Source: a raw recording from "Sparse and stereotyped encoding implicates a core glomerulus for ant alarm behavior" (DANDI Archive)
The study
The authors image the antennal lobe, the brain's first smell centre, in living clonal raider ants (Ooceraea biroi) and ask how alarm pheromones are represented across its glomeruli and how alike this is between individuals. Ants received alarm pheromones, general odorants or paraffin oil as control.

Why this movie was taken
It is one trial of many, not chosen for what it shows; the same ant was also given paraffin oil and this odour again. A worker aged 92-99 days (ie1-DsRed, ObirOrco-QF2, 15xQUAS-GCaMP6s) received 48% 4-methyl-3-hexanol, an alarm pheromone, from 2.3 to 7.3 s. GCaMP6s in olfactory sensory neuron axons brightens as calcium rises. Right antennal lobe; up is lateral, right anterior, though the picture may be rotated or mirrored. Left: fluorescence. Right: rise over the first two volumes, black 0% or less, white +217%; falls are not shown. Two-photon, 40 volumes, about 1.2 s apart, 0 to 47.18 s; 0.385 µm per pixel. Each frame is a maximum projection of 8 of 33 planes (35-140 µm deep), so depth is lost. Sideways movement was cancelled; depth drift and bleaching were not, and may leave speckle, patches or bright edges.

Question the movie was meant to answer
Does fluorescence change in the antennal lobe around the odour, and if so where, when and for how long?

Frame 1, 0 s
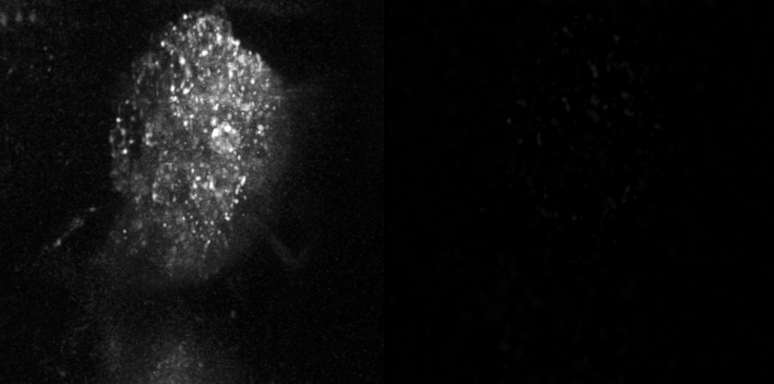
The ant's olfactory sensory neurons are at rest, about two seconds before the odour arrives. Their cell bodies lie in the antenna, where each cell generally uses one odorant receptor together with the co-receptor Orco. Their axons run to the antennal lobe and, in insects generally, those sharing a receptor gather in one or a few glomeruli, where they synapse onto projection neurons and local interneurons. Clonal raider ants have about 500 glomeruli. An odour that opens the receptor channels makes the neurons spike, and calcium enters their terminals, where GCaMP6s reports it. Because Orco drives the sensor, the signal is sensory input to the lobe, not its output.

The experiment asks which glomeruli the alarm pheromone 4-methyl-3-hexanol recruits, few or many, and for how long.

The axon terminals already outline the lobe as a packed, punctate mass with a few rounded, glomerulus-like units, one of them brighter than its neighbours. This resting glow mixes sensor amount, axon density and basal calcium, so the bright unit need not be more active. The rise map is almost empty, as expected since this volume helps set the baseline; its faint scattered flecks probably reflect noise or slight movement.

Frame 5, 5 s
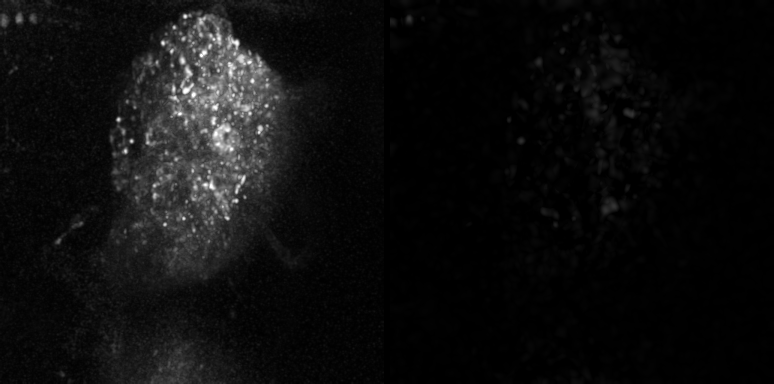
The alarm pheromone has been on for nearly three seconds, yet no glomerulus has clearly lit up: most sensory axons show no strong calcium rise. This argues so far against broad, strong recruitment of the lobe. The brightest resting unit has not brightened, supporting the view that its glow is not a response.

A faint, grainy rise has spread over the lobe since about 2 s. It probably owes much to a slight depth shift, because terminals and loop-like fibres came into or out of focus at that moment, and spots outside the lobe rose too. Two weak but more cohesive patches stand out, one in the half nearer the lobe's tapered end and a compact one toward the opposite end, still present at 4 and 5 s. They could be glomeruli whose neurons have begun to respond, but their small size relative to the surrounding flecks leaves this open. Slow odour delivery or slow GCaMP6s build-up could also delay a clearer signal.

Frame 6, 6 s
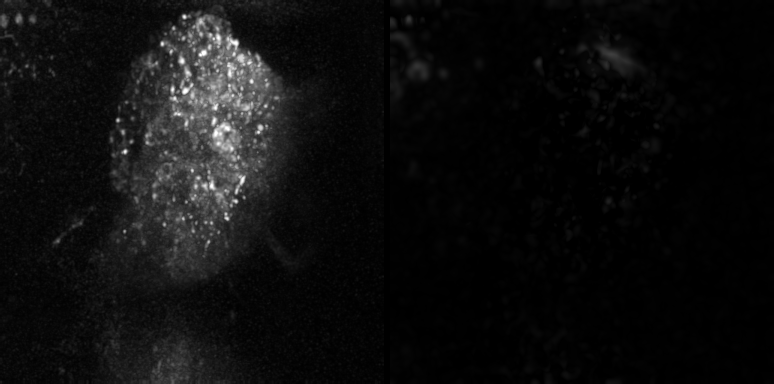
The alarm pheromone is still on, but the sensory axons show no growing calcium signal. The faint rise that had spread over the lobe has mostly faded, and the two patches I flagged as possible glomeruli have faded with it, the compact one shrinking to a spot. Responding terminals would usually hold or build their GCaMP6s signal while odour persists, so this weakens the case for those patches, although rapid adaptation or inhibition of the terminals could also end a brief response.

Movement in depth explains the change better. Specks and a ring-like spot have appeared well outside the lobe, while some terminals inside it have dimmed or lost sharpness. A new streak lies along the lobe's flank near its tapered end. Its elongated shape at the edge suggests tissue entering the imaged depth rather than a glomerulus filling with calcium, but one volume cannot settle this. A small or masked response remains possible.

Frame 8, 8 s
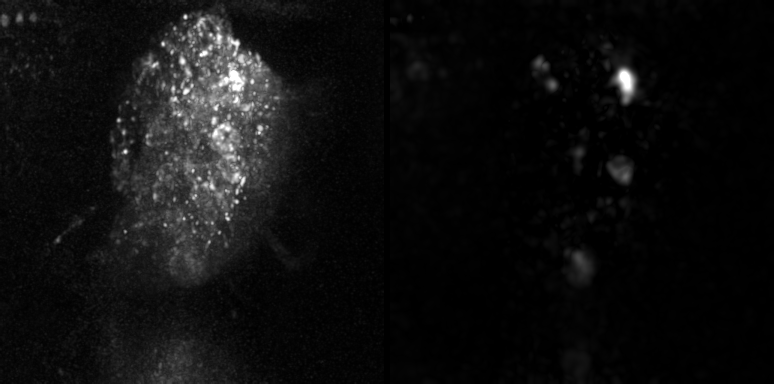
The alarm pheromone is now driving a few groups of sensory axons. Within about two volumes, calcium has risen in a handful of compact, glomerulus-sized units while most of the lobe stays unchanged. The strongest, near the tapered end, was faint at 7 s and is now near the top of the scale (about +200%), visibly bright in the raw fluorescence too. Weaker units have risen in mid-lobe, beside the bright resting unit rather than in it, at the blunt end, and as a small pair on the opposite flank.

Depth drift explains this poorly: these patches grew together while the flank streak and the spots outside the lobe faded. The lack of signal at 6 s therefore reflected delay, not absence of a response.

Onset came about 4–5 s after nominal odour onset, and growth continued past its end at 7.3 s. Slow odour arrival and lingering vapour probably contribute, with GCaMP6s lag adding a little. The faint glow beyond the blunt end remains unexplained.

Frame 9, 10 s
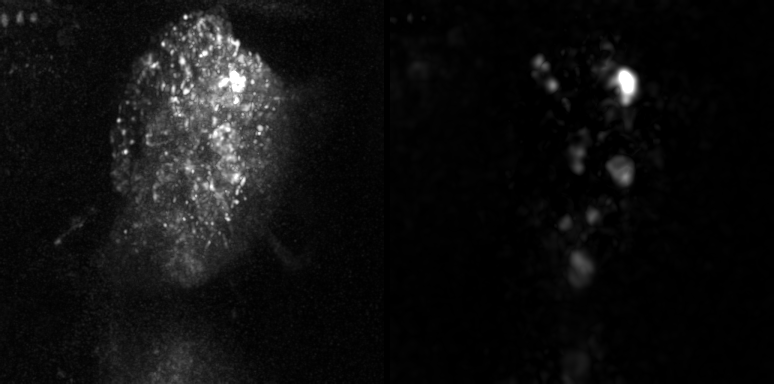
The response is still building, and more sensory axon groups have joined it, although the alarm pheromone nominally ended almost 3 s ago. Two new compact units have risen between mid-lobe and the blunt end, where only flecks showed at 8 s, and a faint mid-lobe smear has resolved into a paired patch. The units already active hold or strengthen in place, as expected for fixed glomeruli. The strongest now exceeds the display limit over a wider area, so its further growth cannot be judged; its side bulge and tail may be neighbouring glomeruli overlapping in projection.

The late units may receive neurons less sensitive to this odour, or slower or weaker signals that only now emerge from the noise. Lingering vapour or continued firing probably sustains the rise; slow GCaMP6s decay could prolong a signal but would not readily explain new units. Recruitment remains sparse, with most of the lobe unchanged.

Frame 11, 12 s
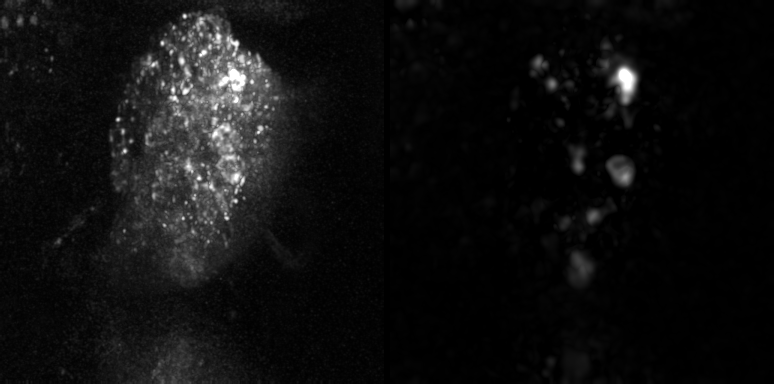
The response has stopped spreading and is passing its peak: no clear new group joins, and the same sensory axon groups are active nearly 5 s after the alarm pheromone nominally ended, but they no longer move together. The large mid-lobe and blunt-end units crest at 11 s and by 12 s have each lost nearly a fifth of their rise. The strongest unit still exceeds the display limit, over an area about one-third smaller than at 10 s. One late unit has dimmed, while its partner and the lower half of the mid-lobe paired patch climb until 11 s and then hold, as does the flank pair.

Such unequal peaks mean that calcium entry is already easing in some terminals while it continues in others. A 5 s pulse reaching the antenna several seconds late, sampled by receptors of different sensitivity, would fit; lingering vapour, adaptation or prolonged firing would also fit, and drift could add small differences.

Within the large unit, the rise is uneven, stronger along the rim and at one spot. In many insects sensory axons end mainly in a glomerulus's outer layer, which could explain this, as could overlapping glomeruli.

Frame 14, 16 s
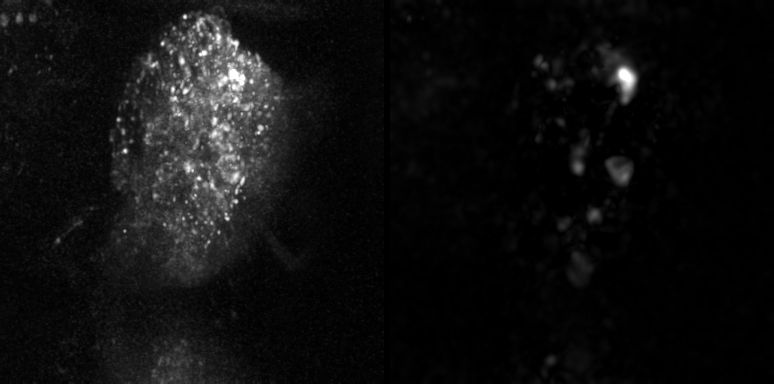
The alarm-pheromone response is now declining, while the same sensory axon groups stay above baseline almost 9 s after the odour nominally ended. The blunt-end unit has lost about 40% of its 12 s rise and the large mid-lobe unit about a quarter. The brighter of the late pair still climbed to its peak at 13 s before dimming. The strongest unit exceeds the display limit over a steadily smaller area, so its calcium has probably begun to fall too. The mid-lobe paired patch has barely changed.

This gradual, staggered fall suggests that calcium entry is waning rather than stopping abruptly, since GCaMP6s usually loses much of its signal within a few seconds. Lingering vapour or continued firing could sustain it, and the unequal timing may reflect receptor sensitivity or adaptation.

The flank pair behaves differently: it drops sharply in the single volume between 12 and 13 s, then holds near +50% at its brightest points. A step that then stops looks more like a change of focus than calcium decay, and a patch outside the lobe brightened in the same volume.

The large unit's uneven pattern persists, favouring real structure over noise. New faint haze beside the strongest unit and spots beyond the blunt end are probably drift, not fresh recruitment.

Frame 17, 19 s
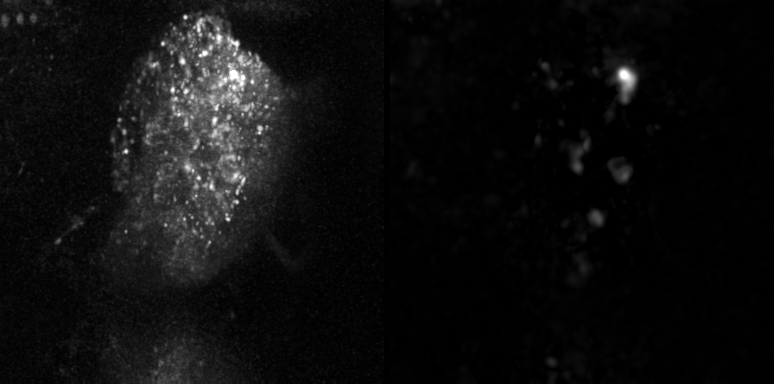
The alarm-pheromone response keeps declining, but unevenly: almost 12 s after nominal odour offset, some sensory axon groups are nearly back to baseline while others still hold calcium. The dimmer late unit fell step by step and is now barely detectable, and the blunt-end unit has faded to a faint patch. The large mid-lobe unit dims more slowly. The brighter late unit has hardly changed, and the strongest unit still exceeds the display limit, over a smaller core.

The late pair rose together but now separates, so a single shared odour time course does not easily explain both. Receptors of different sensitivity, sampling the same falling vapour, would give such staggered endings; so could differences in adaptation or calcium clearance. Weak signals also reach the noise sooner.

The haze beside the strongest unit persisted to 18 s, then largely vanished in one volume as the mid-lobe paired patch broadened. This abrupt mixed change suggests drift, so the broadening is probably not renewed activity.

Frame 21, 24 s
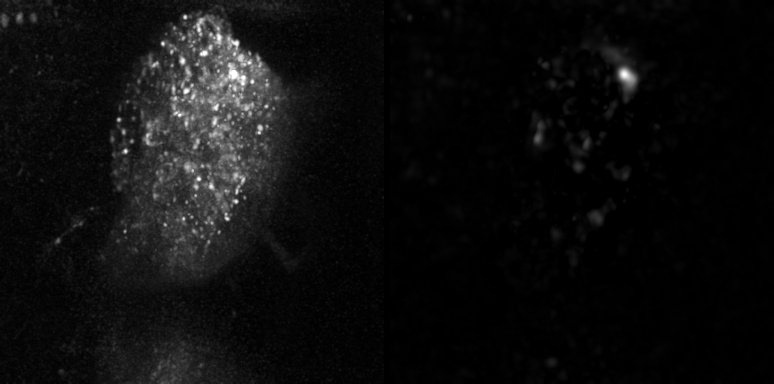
The alarm-pheromone response is close to ending in most recruited glomeruli, yet the strongest sensory axon group still holds high calcium almost 17 s after nominal odour offset. Its core remains near the display limit while its tail dims, so the tail may belong to a neighbouring glomerulus that recovers faster. The large mid-lobe unit has shrunk to a faint crescent and the blunt-end unit is barely detectable. In the mid-lobe paired patch, the lower half still holds about half its peak rise, while the upper half gives way to a rod-like spot beside it, which has brightened in raw fluorescence too and is probably a fibre drifting into the imaged depth. One simple explanation for the staggered endings is that falling vapour now activates mainly the most sensitive neurons, though a large signal also takes longest to reach the noise.

A patch along the flank opposite the strongest unit has strengthened unevenly, dipping at 22 s. The brighter late unit dips in the same volume, and the haze beside the strongest unit comes and goes, so depth drift is likelier than late recruitment. A faint spot that appears abruptly near the dim late unit lies about 4–5 µm from it, while the unit itself stays near baseline, so this is not a revival.

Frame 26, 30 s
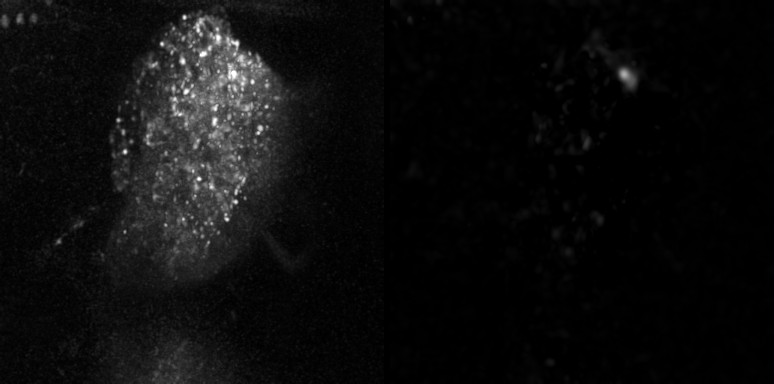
The strongest sensory axon group has now begun a clear decline. Its core has dropped below the display limit, so for the first time since the response peaked its fall can be followed directly: from above +200% at 24 s to about +140% at 30 s, almost 23 s after nominal odour offset. That far outlasts GCaMP6s decay from a single brief calcium rise, so calcium has probably kept entering these terminals, through lingering vapour or continued firing.

The adjoining shoulder falls in proportion to the core, keeping a little under half its rise, as expected if it is the edge of the same unit. Only the thin tail recovers faster and is nearly gone, which would fit a separate, overlapping glomerulus but not prove it.

The other recruited groups are mostly near baseline. The large mid-lobe unit's crescent has disappeared, the lower half of the mid-lobe paired patch has sunk to about +12%, and the brighter late unit has shrunk to a faint spot, while the rod-like mid-lobe spot lingers. The flank patch faded and flickered, as drift would predict. Many flecks dimmed together in the last volume, so part of that final drop is probably a focus change.

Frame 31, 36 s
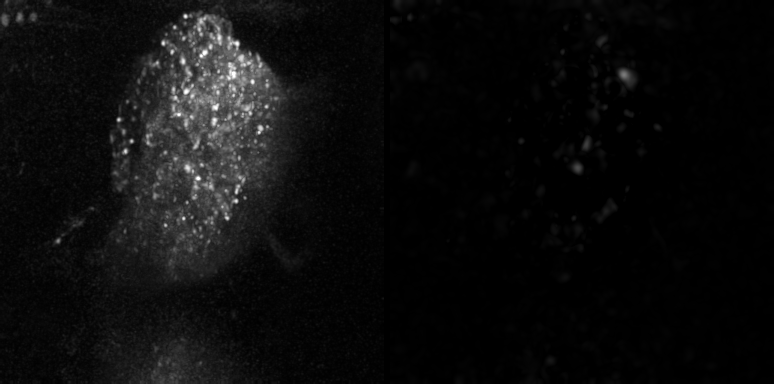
The strongest sensory axon group is still recovering slowly, nearly 29 s after nominal odour offset. Its core dims in place from about +140% to about +97%, so calcium entry is probably tapering off as residual vapour or prolonged firing wanes.

One recruited site brightens again. A compact spot appears faintly at 33 s, strengthens at 34 s and reaches almost +60% by 36 s, at the same position as the lower half of the mid-lobe paired patch, which peaked near +90% and had almost returned to baseline. It is visible in raw fluorescence too. Renewed or spontaneous calcium entry into those terminals could do this; so could a small return of focus to a depth where that unit lies. The second reading is favoured because mid-lobe terminals changed focus, spots well outside the lobe also rose, and no other recruited unit revived. The movie cannot exclude activity.

The faint elongated patch near the late units lies where the compact patch flickered at 4–5 s, before the response, and the surrounding flecks also resemble the pattern seen then. The tissue has probably drifted back toward that depth, so this patch is unlikely to be a residual response.

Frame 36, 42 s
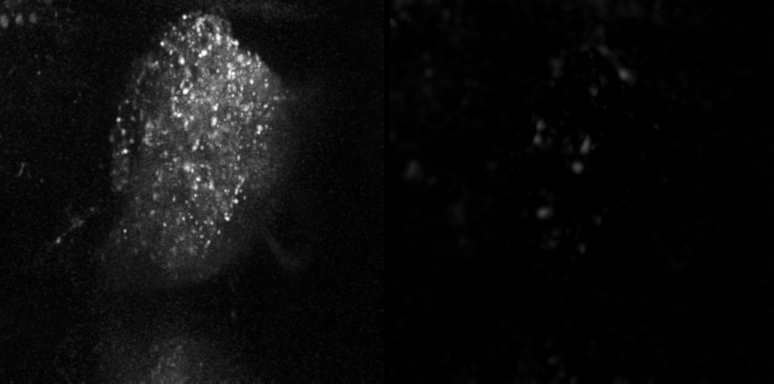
The strongest sensory axon group is approaching baseline, its compact core falling from about +97% to just under +60% by 42 s, almost 35 s after nominal odour offset. The remaining calcium entry is therefore probably weak. The glow beside it widens at 38 s, becomes a streak along the lobe's edge at 41 s and largely vanishes one volume later. Drift of the edge explains this better than renewed firing; a similar streak ran along this margin at 6 s, before any clear response.

A compact patch toward the blunt end appears abruptly at 40 s and holds, about 9 µm from the nearest recruited unit. Two small flank spots strengthen at 41 s, at the site that flickered around 24 s. Spontaneous calcium entry or returning activity could do this, but a patch outside the lobe also fluctuates and many flecks changed together between 36 and 38 s, favouring focus changes.

The re-brightened half of the mid-lobe paired patch stays level at about +50–60% while the strongest group falls. It is therefore not following the waning odour drive seen in that group, which fits a new focal plane better than decaying calcium, though sustained activity in that unit remains possible.

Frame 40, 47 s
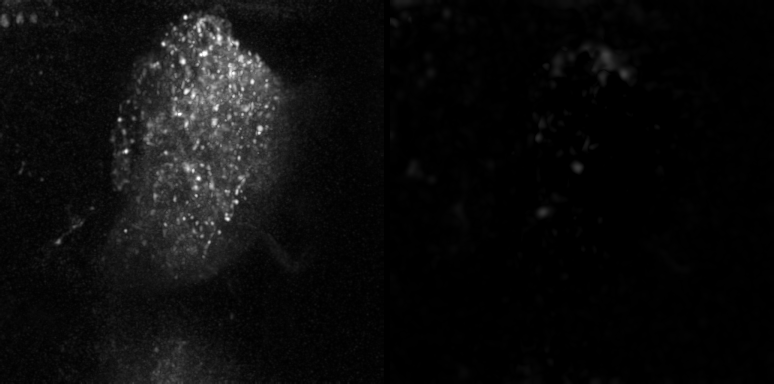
Most sensory axon groups are back near baseline almost 40 s after nominal odour offset. The strongest group's small core, still near +50%, barely stands out from a haze that spread around the tapered end between 44 and 45 s. That haze follows the lobe's curved margin rather than filling a compact unit, so it is probably the edge shifting in depth and not renewed firing, though weak late activity there cannot be excluded. The flank spots fade, and the blunt-end patch weakens by about a quarter. The lower half of the mid-lobe paired patch is the exception: it ends nearly level, at about half its peak rise. Such steadiness, long after the odour, suggests a changed focal plane or slow baseline shift more than continuing odour drive.

Overall, this trial shows sparse, prolonged input: a few glomerulus-sized axon groups activated from about 7–8 s, peaked between about 10 and 14 s, then recovered at unequal rates, one of them brightening again from 33 s. The paraffin-oil and repeat trials must show whether the same groups respond specifically and reliably; inhibition would be invisible in this rise map.

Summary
Olfactory sensory neurons carry odour information from the antenna to glomeruli in the antennal lobe. In insects generally, axons sharing a receptor converge on one or a few glomeruli, so each odour activates a particular set. GCaMP6s here reports calcium in those axons, the lobe's input.

The alarm pheromone was on from 2.3 to 7.3 s. Until about 6 s the lobe showed only faint, grainy changes, mostly attributable to drift. At 7–8 s calcium rose in a few compact, glomerulus-sized units, most strongly near the tapered end. More joined by 10 s, and the units peaked at different times between about 10 and 14 s. Recovery was uneven: the blunt-end and large mid-lobe units fell first, the flank pair dropped in one step at 13 s and then lingered, most units were near baseline by 24–30 s, and the strongest stayed raised beyond 36 s, barely standing out by 47 s. One mid-lobe unit brightened again from 33 s, probably through drift. Late delivery could explain the onset: a related study describes a 3 s delay in switching air through the odour vial (PMC11265976), though whether the stated times include it is unknown. Lingering vapour or continued firing could explain the long tail.

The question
Yes: fluorescence rose after odour onset, in several compact units while most of the lobe showed no clear rise. They lay near the tapered end, in mid-lobe, on the opposite flank and toward the blunt end. The rise emerged at 7–8 s, peaked near 10–14 s (frames at 8, 10 and 12 s), and had mostly faded by 30 s, except in the strongest unit (frames at 16, 30 and 47 s). The movie answers where and when clearly for the main units, but only partly for weak or late patches, which drift can mimic, and for the strongest unit's peak, which exceeded the display limit. This trial alone cannot show specificity or repeatability. The same ant's other trials help: paraffin oil produced no comparable units at 8–14 s, whereas the repeat raised the same main places again from about 7 s, with additional patches. One control does not establish specificity for this odour.

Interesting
1. The strongest axon group outlasts the other first responses by 10 s or more. In the repeat it was again the strongest and among the last to fade, but it fell to about +45% by 30 s, against +140% here. Its neurons may be the most sensitive to residual vapour, or may adapt less. The difference is fairly certain, its cause is not, and a larger signal also takes longer to fade. Test with a concentration series, and measure odour at the antenna with a photoionisation detector.

2. The lower half of the mid-lobe paired patch peaked near +90%, fell to about +12% by 30 s, then returned to +50–60% from 34 s and stayed raised. Renewed activity is possible, but compact mid-lobe patches also appeared late in the paraffin-oil trial, so drift is likelier; confidence is moderate. Test with every imaged plane and a calcium-insensitive label. Drift and bleaching probably also explain why the rounded unit that was bright at rest fades, since it does so under paraffin oil too.

3. The large mid-lobe unit was brighter along part of its rim at 12 and 16 s. Sensory terminals may concentrate in an outer layer, or neighbouring glomeruli may overlap; confidence is moderate in the pattern, low in the cause. Test with single-plane imaging and synaptic staining.

